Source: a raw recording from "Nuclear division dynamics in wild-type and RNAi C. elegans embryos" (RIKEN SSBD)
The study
A collection of 3D time-lapse DIC recordings of early C. elegans embryos, either wild type (N2) or with one gene silenced by RNAi, made to measure nuclear division dynamics.

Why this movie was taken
It is one recording of many, and one of two listed here for RNAi of pbs-6 (C02F5.9), a gene named for a proteasome beta subunit; four wild-type recordings are listed with it. It was not chosen for what it shows and may be uneventful. Imaging is label-free DIC, so there is no fluorescent marker and grey levels reflect optical relief. The six panels (three across, two down) are focal planes of the same embryo, 3.5 µm apart, in reading order; a nucleus can pass from one panel to the next. Scale is 0.158 µm per pixel. There are 178 frames, 40 s apart, from 0 to 118.0 min; time since fertilisation is not recorded, and anterior is not marked. Each frame was shrunk and divided by its median brightness, so overall brightness changes cannot be read. In this copy 112 frames are missing and black, leaving about 66 usable; events in the gaps cannot be seen or timed exactly.

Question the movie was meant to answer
When and where do nuclei and cells divide in an early embryo after pbs-6 RNAi, and does this differ from wild type?

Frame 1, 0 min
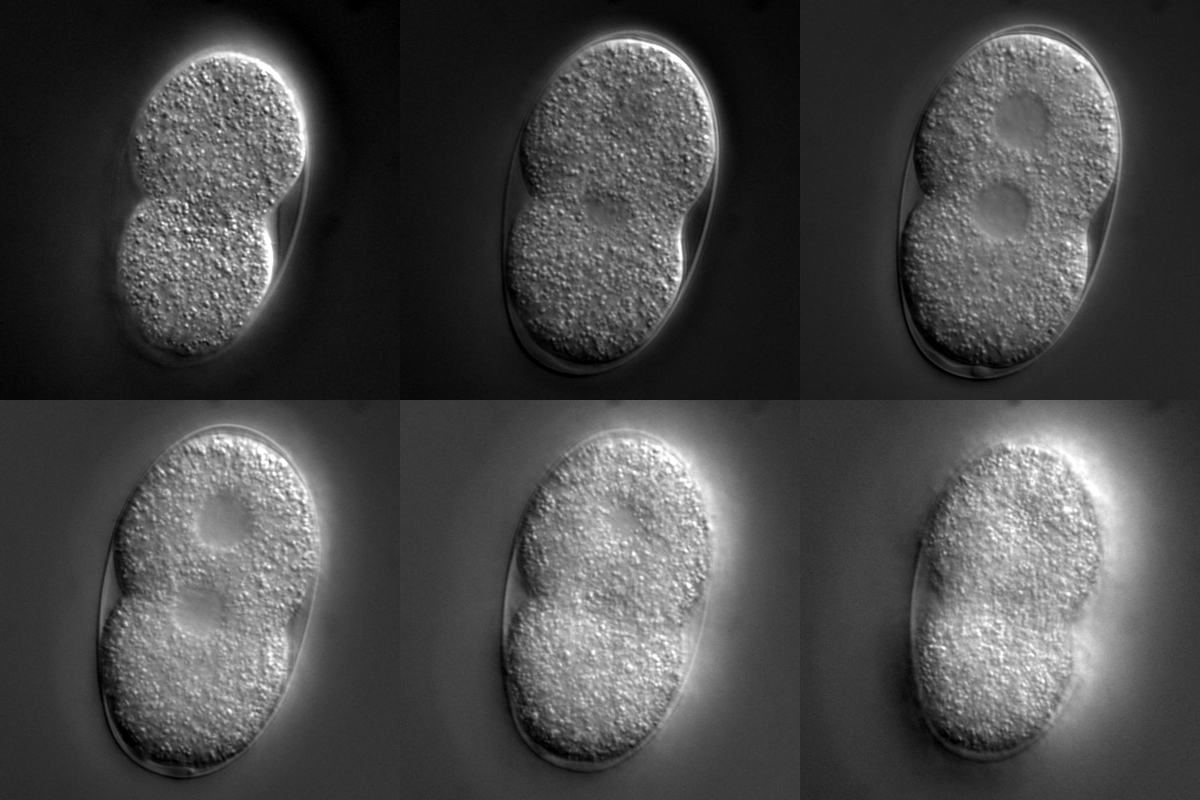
This is an early *C. elegans* embryo inside its eggshell. Yolk granules pack the cytoplasm and give DIC texture, while nuclei exclude them and appear smooth. Normally, after meiosis, the sperm centrosomes help polarise the zygote. Actomyosin contracts mostly in the anterior, sometimes forming a transient pseudocleavage furrow, while microtubules and dynein draw the pronuclei together for the first, asymmetric division into AB and P1. pbs-6 encodes a 20S proteasome beta subunit. Proteasomes destroy ubiquitinated proteins, including cyclin B and securin, so losing them could delay or block mitotic exit and chromosome separation. How strongly RNAi depleted pbs-6 here is unknown.

The embryo is most likely still one cell at pseudocleavage, before its first mitosis. A deep waist pinches the surface, but no membrane is seen crossing it, and one of the two round pronuclei sits squarely at the waist, where a partition should lie in a two-cell embryo. The other occupies the larger lobe, and the smaller lobe shows no nucleus of its own. A small body at the smaller lobe's tip may be a polar body; if so, that end is probably anterior and the pronucleus at the waist is maternal, migrating toward the sperm pronucleus. Two formed pronuclei suggest that meiosis was completed, so some proteasome activity probably remained.

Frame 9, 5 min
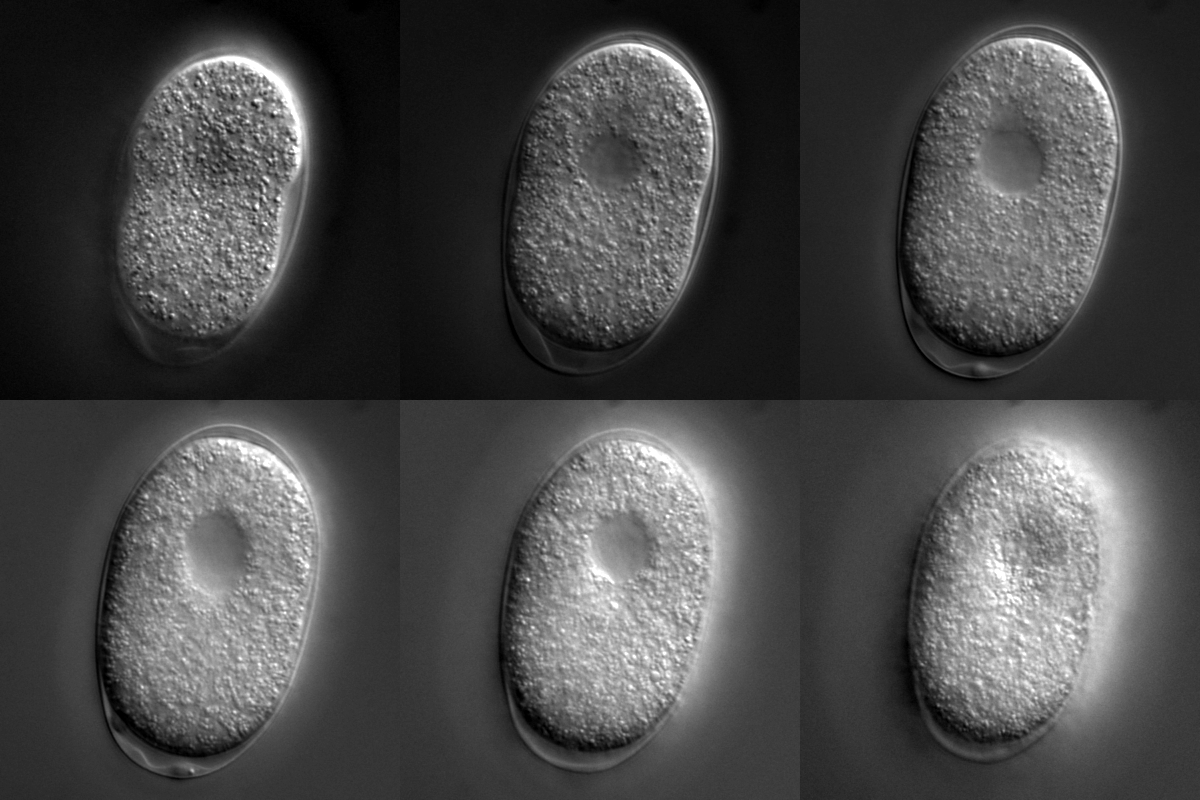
The embryo has completed pronuclear meeting, which confirms that it is one cell: the waist relaxes without leaving a partition, as a pseudocleavage furrow does when cortical contractility falls. The pronucleus at the waist does most of the travelling while the other barely moves, so it is probably the maternal one, drawn by dynein along microtubules from the sperm centrosomes. That makes the meeting end posterior, opposite the probable polar body.

By 3 min the pronuclei lie flattened against each other with a clear boundary between them. By 5 min one round profile spans four focal planes at nearly the same position, slightly nearer the cell centre. The pronuclei have probably become stacked in depth as the complex turns to bring its centrosomes onto the long axis, rather than fused, since worm pronuclei normally stay separate until mitosis; the centrosomes themselves are not resolved. The smooth profile persists, so nuclear envelope breakdown is not yet evident, and no pbs-6 defect shows in migration or meeting.

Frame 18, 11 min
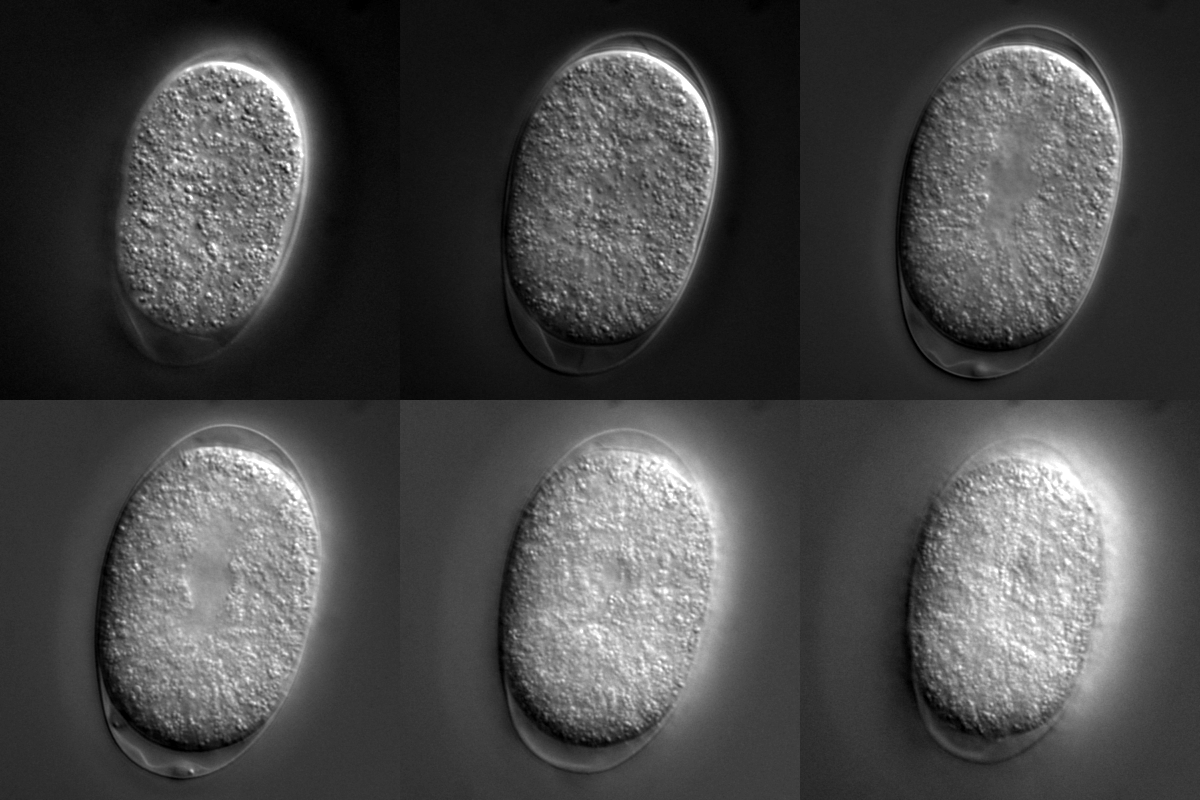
The zygote centres its pronuclear complex, then enters mitosis. By 7 min the complex has moved from the posterior half to near the cell centre, probably pulled along astral microtubules by dynein. By 9 min its sharp border is fading, so nuclear envelope breakdown probably began between 7 and 9 min, as CDK1 activity dismantled the lamina and pores. The last cortical notch has also smoothed out, and the cell draws back from the shell at the posterior end, which suggests mitotic rounding.

At 11 min the yolk-free area is elongated along the long axis, with granules in streaks fanning out from it, as expected when spindle microtubules exclude yolk and asters align it. The spindle spans two planes, slightly tilted, and appears shifted posteriorly, consistent with stronger posterior pulling. Chromosomes are unresolved, so metaphase and early anaphase cannot be distinguished. No cleavage furrow is visible. Mitotic entry succeeded; the coming exit is the sharper test of proteasome loss.

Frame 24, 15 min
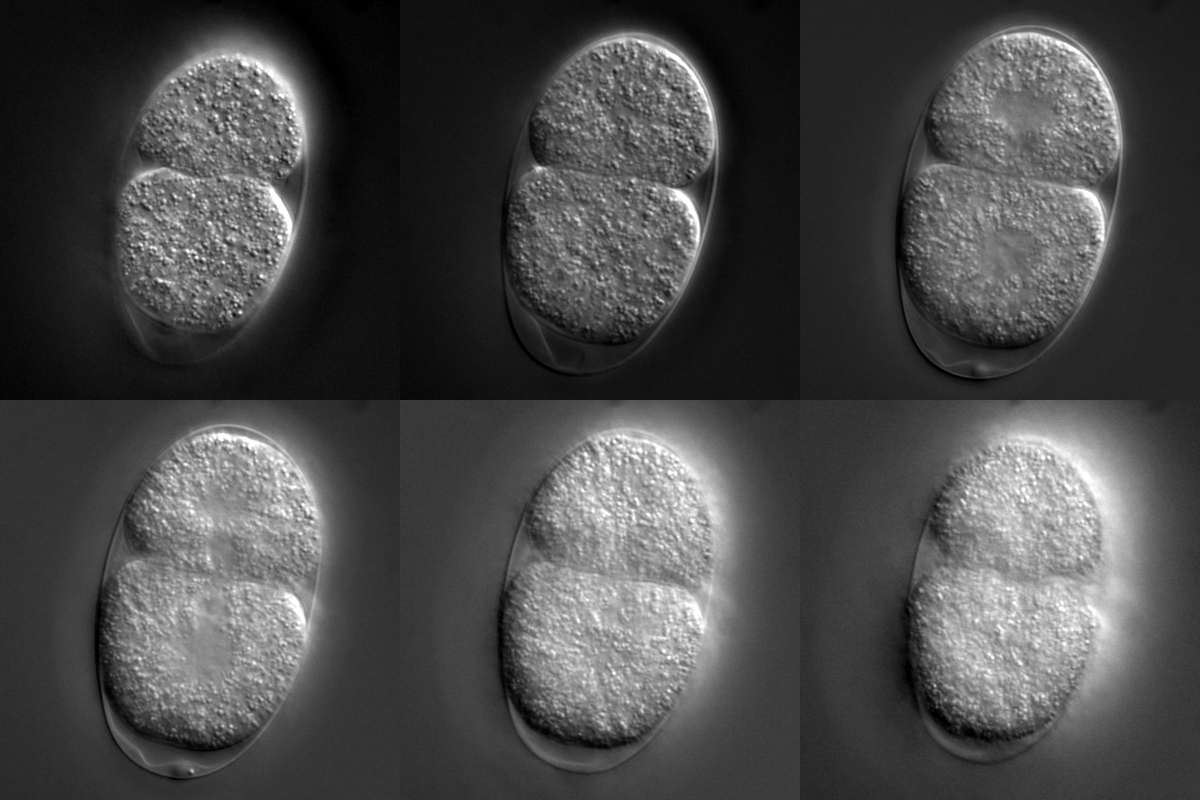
The zygote completes its first mitosis and divides asymmetrically. By 13 min the yolk-free spindle region has become a long, narrow band reaching toward the posterior end, while shallow indentations appear at the cell's flanks. Anaphase elongation and furrow onset therefore fall between 11 and 13 min. By 15 min a partition crosses all six planes, built by an actomyosin ring that the midzone and asters probably positioned; final abscission cannot be judged.

The cell opposite the probable polar body is smaller, so it is most likely P1 and the other AB, supporting the assigned axis. In P1 the clear area is broad and flattened across the axis, as expected when cortical forces spread the posterior aster; in AB it is rounder. Sharp nuclear borders are not yet evident.

Between 3 and 8 min pass from probable envelope breakdown to a complete partition, which brackets the roughly 5 min seen in a wild-type recording of the same collection, so there is no gross mitotic delay. Enough proteasome activity probably remained to destroy cyclin B and securin, although chromosome segregation itself is unresolved.

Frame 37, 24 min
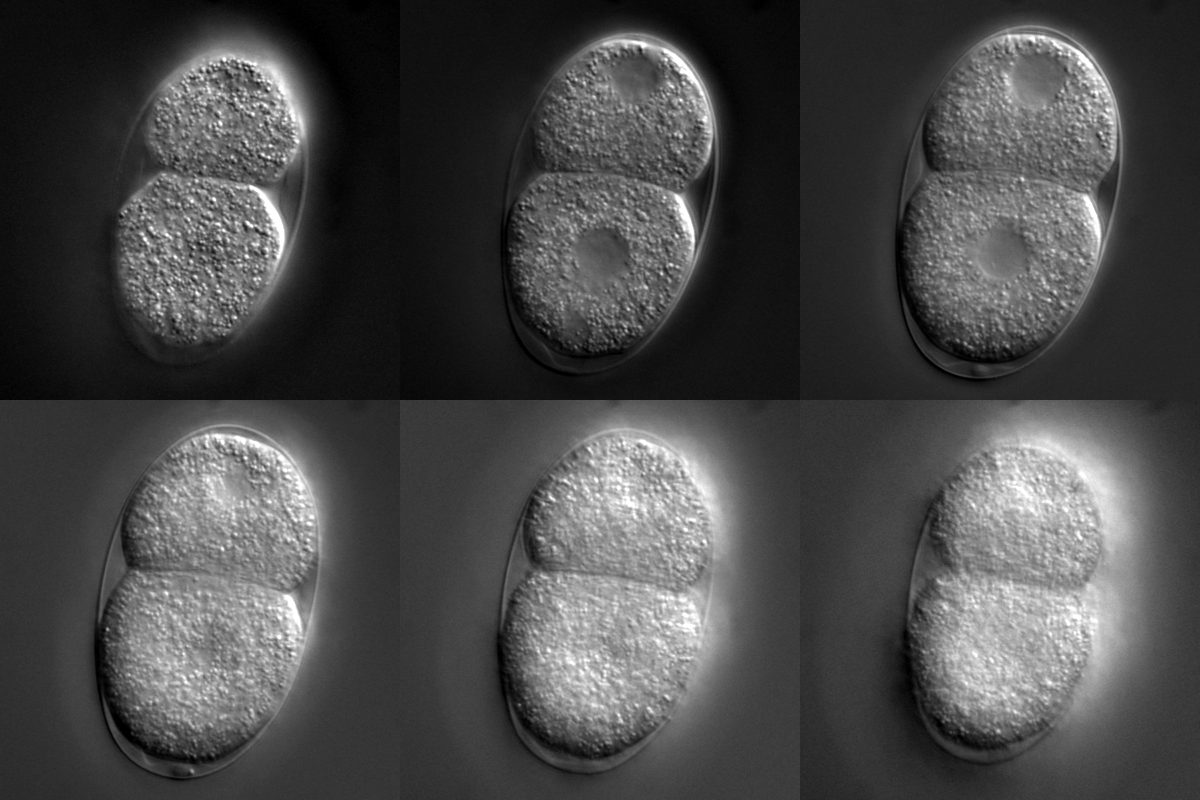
The two cells pass through interphase: each rebuilds a nuclear envelope, and the nuclei probably grow by importing protein through restored pores and replicate DNA, which DIC cannot show. By 21 min, the vague clear areas left by mitosis have become rounded nuclei, and by 24 min both have sharper borders. AB's nucleus is near its cell centre, while P1's has moved close to the posterior cortex, probably positioned by dynein and microtubules attached to its centrosomes. AB also spreads into the space near the anterior shell, as expected when mitotic cortical tension relaxes.

Nuclear reassembly implies that CDK1 activity fell and mitotic exit succeeded, strengthening the case for residual proteasome activity. Neither envelope has visibly broken down, roughly 10 min after cleavage; that alone does not establish a delay. A small smooth patch near AB's anterior cortex might be an internalised polar body, a micronucleus or merely a yolk-free area; one plane cannot distinguish these.

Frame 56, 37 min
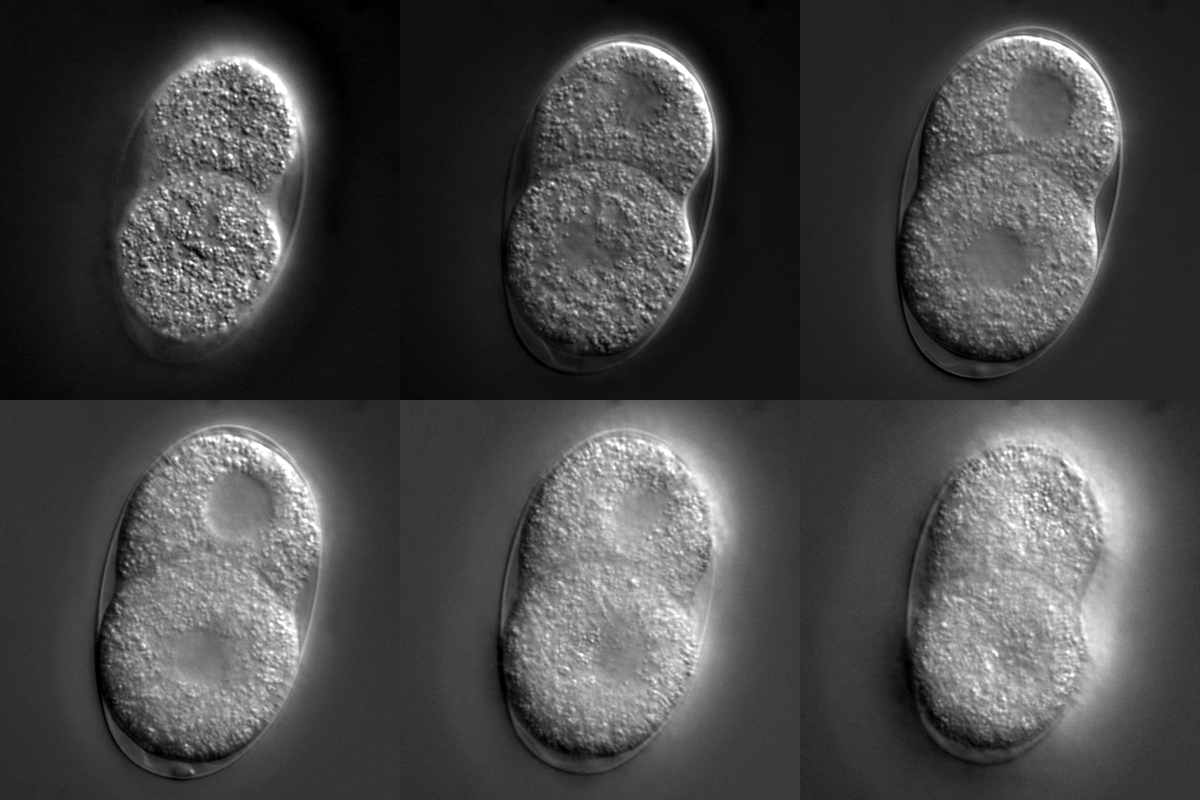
AB enters its second mitosis while P1 remains in interphase, preserving the order expected in wild type. That asynchrony normally reflects AB's richer supply of PLK-1 and CDC-25 and P1's slower replication. Both nuclei grow through 31 min. By 37 min AB's sharp nuclear border is gone, so its envelope probably broke down between 31 and 37 min, while P1's large nucleus keeps a clear edge and moves away from the posterior cortex.

AB's remaining yolk-free area is irregular, shifts sideways through the planes, and has granules streaming from it, suggesting a spindle tilted in depth and roughly across the long axis; its mitotic stage is unclear. AB also rounds and bulges into P1, as expected if mitotic cortical tension rises; no furrow is evident.

About 16–24 min between cleavage and AB's envelope breakdown seems long compared with roughly 10 min in many wild-type recordings. Reduced proteolysis might prolong interphase, but temperature or imaging stress could contribute.

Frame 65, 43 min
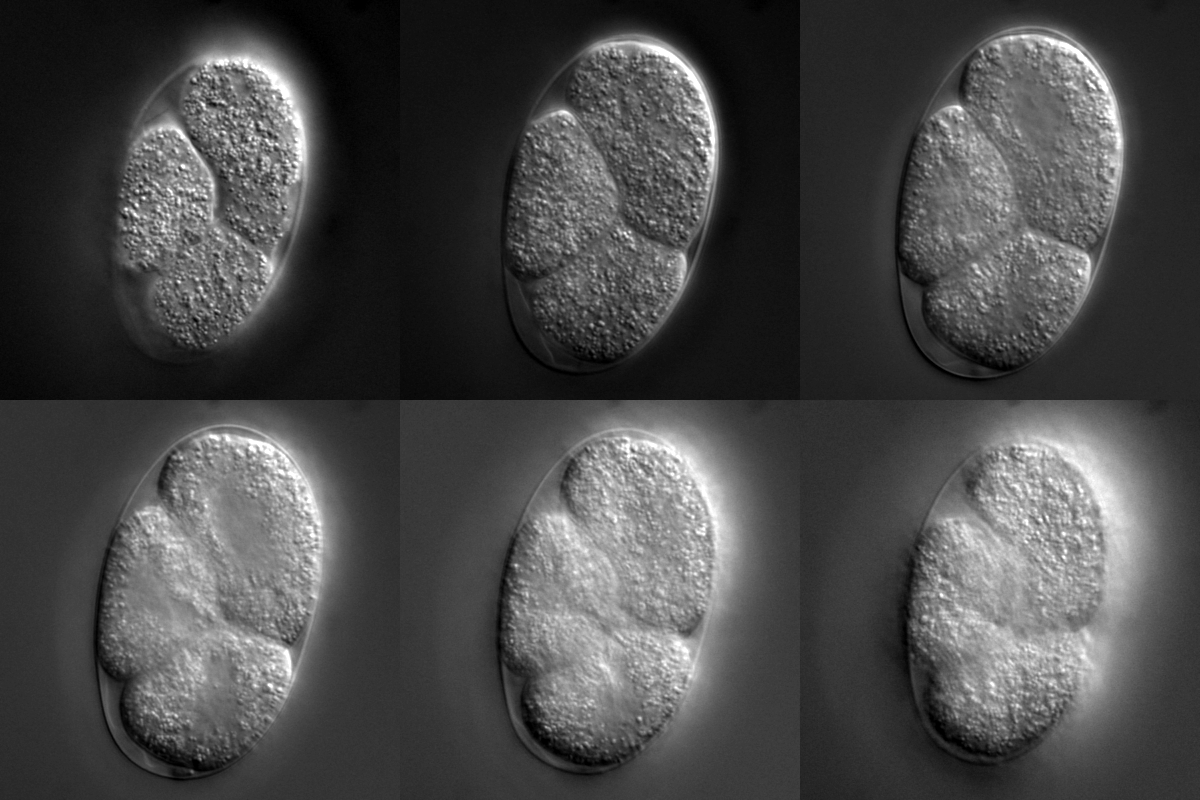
AB completes mitosis and divides across the embryo, while P1 follows it into mitosis. At 39 min, AB has widened and its yolk-free zone is a transverse band, consistent with anaphase; P1's nucleus is still sharply bounded. By 43 min, AB has formed two daughters, with a clear partition in the middle planes but less distinct in the outer ones, so final abscission cannot be judged. One daughter stays anterior as probable ABa; the other, probable ABp, lies farther posterior against P1's flank. In wild type, this skew arises as the eggshell confines the elongating AB spindle, and ABp's side becomes dorsal.

P1 has stretched along the opposite side, touching both AB daughters. Its sharp nucleus has become a blurred, elongated clear area, so its envelope probably broke down between 39 and 43 min, with a spindle roughly along its long axis. No P1 furrow is visible. AB's exit from mitosis again argues against a complete proteasome block.

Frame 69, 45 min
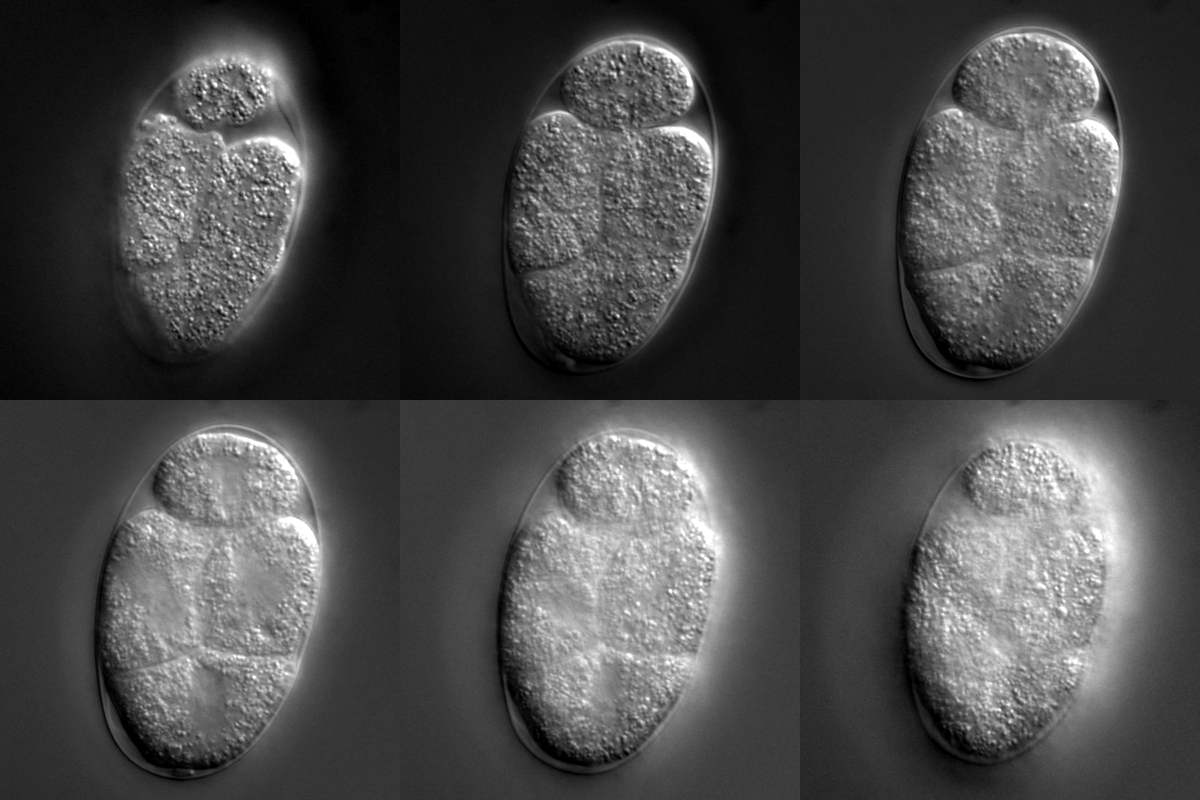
P1 completes its mitosis and divides asymmetrically along the long axis, giving the four-cell embryo. It begins to pinch between 43 and 45 min: both flanks first indent around a yolk-free band, probably spindle midzone, and by 45 min a curved partition separates the daughters. The smaller posterior cell is probably P2 and the larger is EMS, as expected when PAR polarity shifts the P1 spindle posteriorly.

EMS settles beside ABp, with ABa anterior and P2 posterior, the usual diamond arrangement. P2 touches both neighbours, allowing the known signals: APX-1 to GLP-1 on ABp, and MOM-2/Wnt to EMS. The EMS–ABa boundary is faint in the outer planes but clear at mid-depth, so their contact is probably tilted, not fused.

P1 cleaves roughly 2–6 min after envelope breakdown, close behind AB, so neither mitotic exit nor the AB–P1 order is grossly disturbed. No daughter shows a sharply bounded nucleus yet.

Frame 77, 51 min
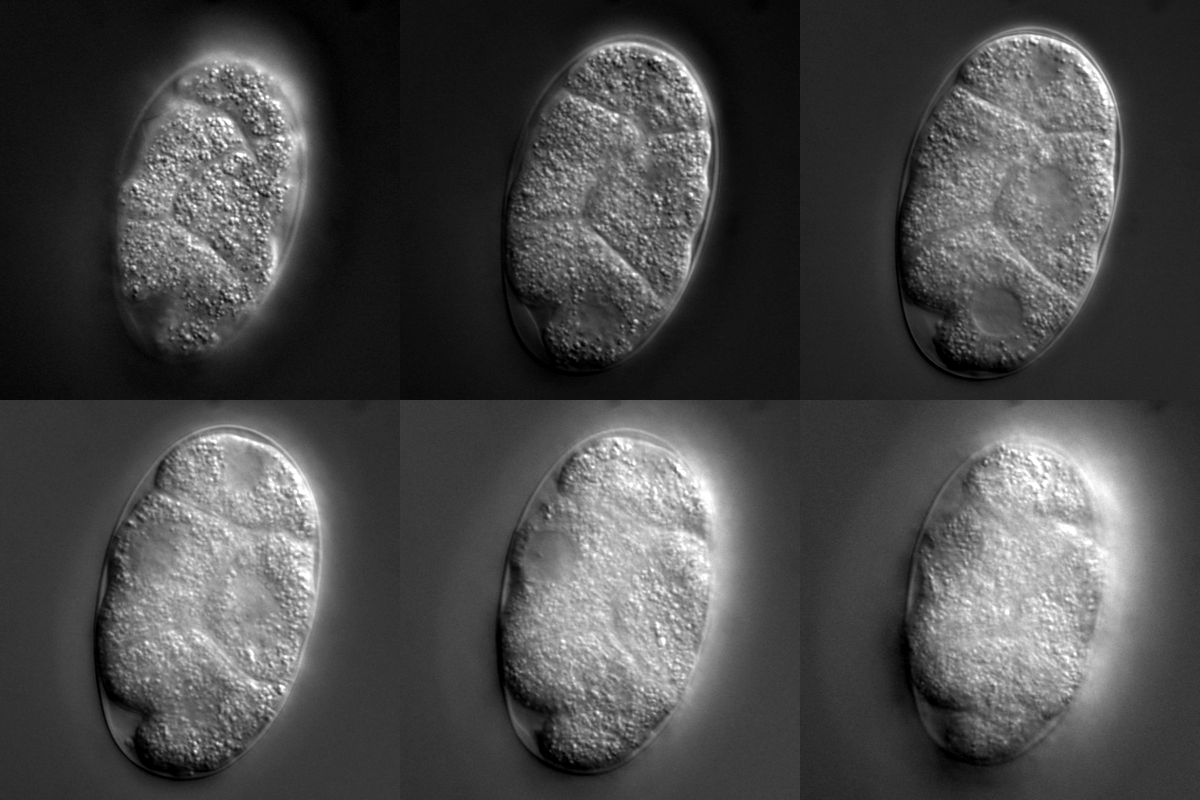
The embryo settles into four-cell interphase: every cell rebuilds a nucleus, and the cells relax and press together. P2, the last-born posterior cell, is still round and partly separated from its neighbours at 48 min. By 51 min it has flattened against both, and the mid-cell boundaries have tilted as ABp shifts posteriorly and EMS anteriorly; falling mitotic cortical tension plus cadherin adhesion inside a rigid shell probably drive this.

ABa and ABp, whose mother left mitosis first, have the clearer nuclei: ABa's is sharply bounded and has moved between planes since 48 min, and ABp's is round and lies deep beside its free cortex. The EMS nuclear area is still broad and soft-edged and P2's is small and faint, as expected of daughters of P1, which divided a few minutes later; focal depth may add to the difference.

ABa pinches near its anterior end from 48 min, without a visible partition. With an intact nucleus beside the notch, this is probably pseudocleavage-like cortical contraction rather than division.

Nuclear reassembly in all four cells again indicates successful mitotic exit.

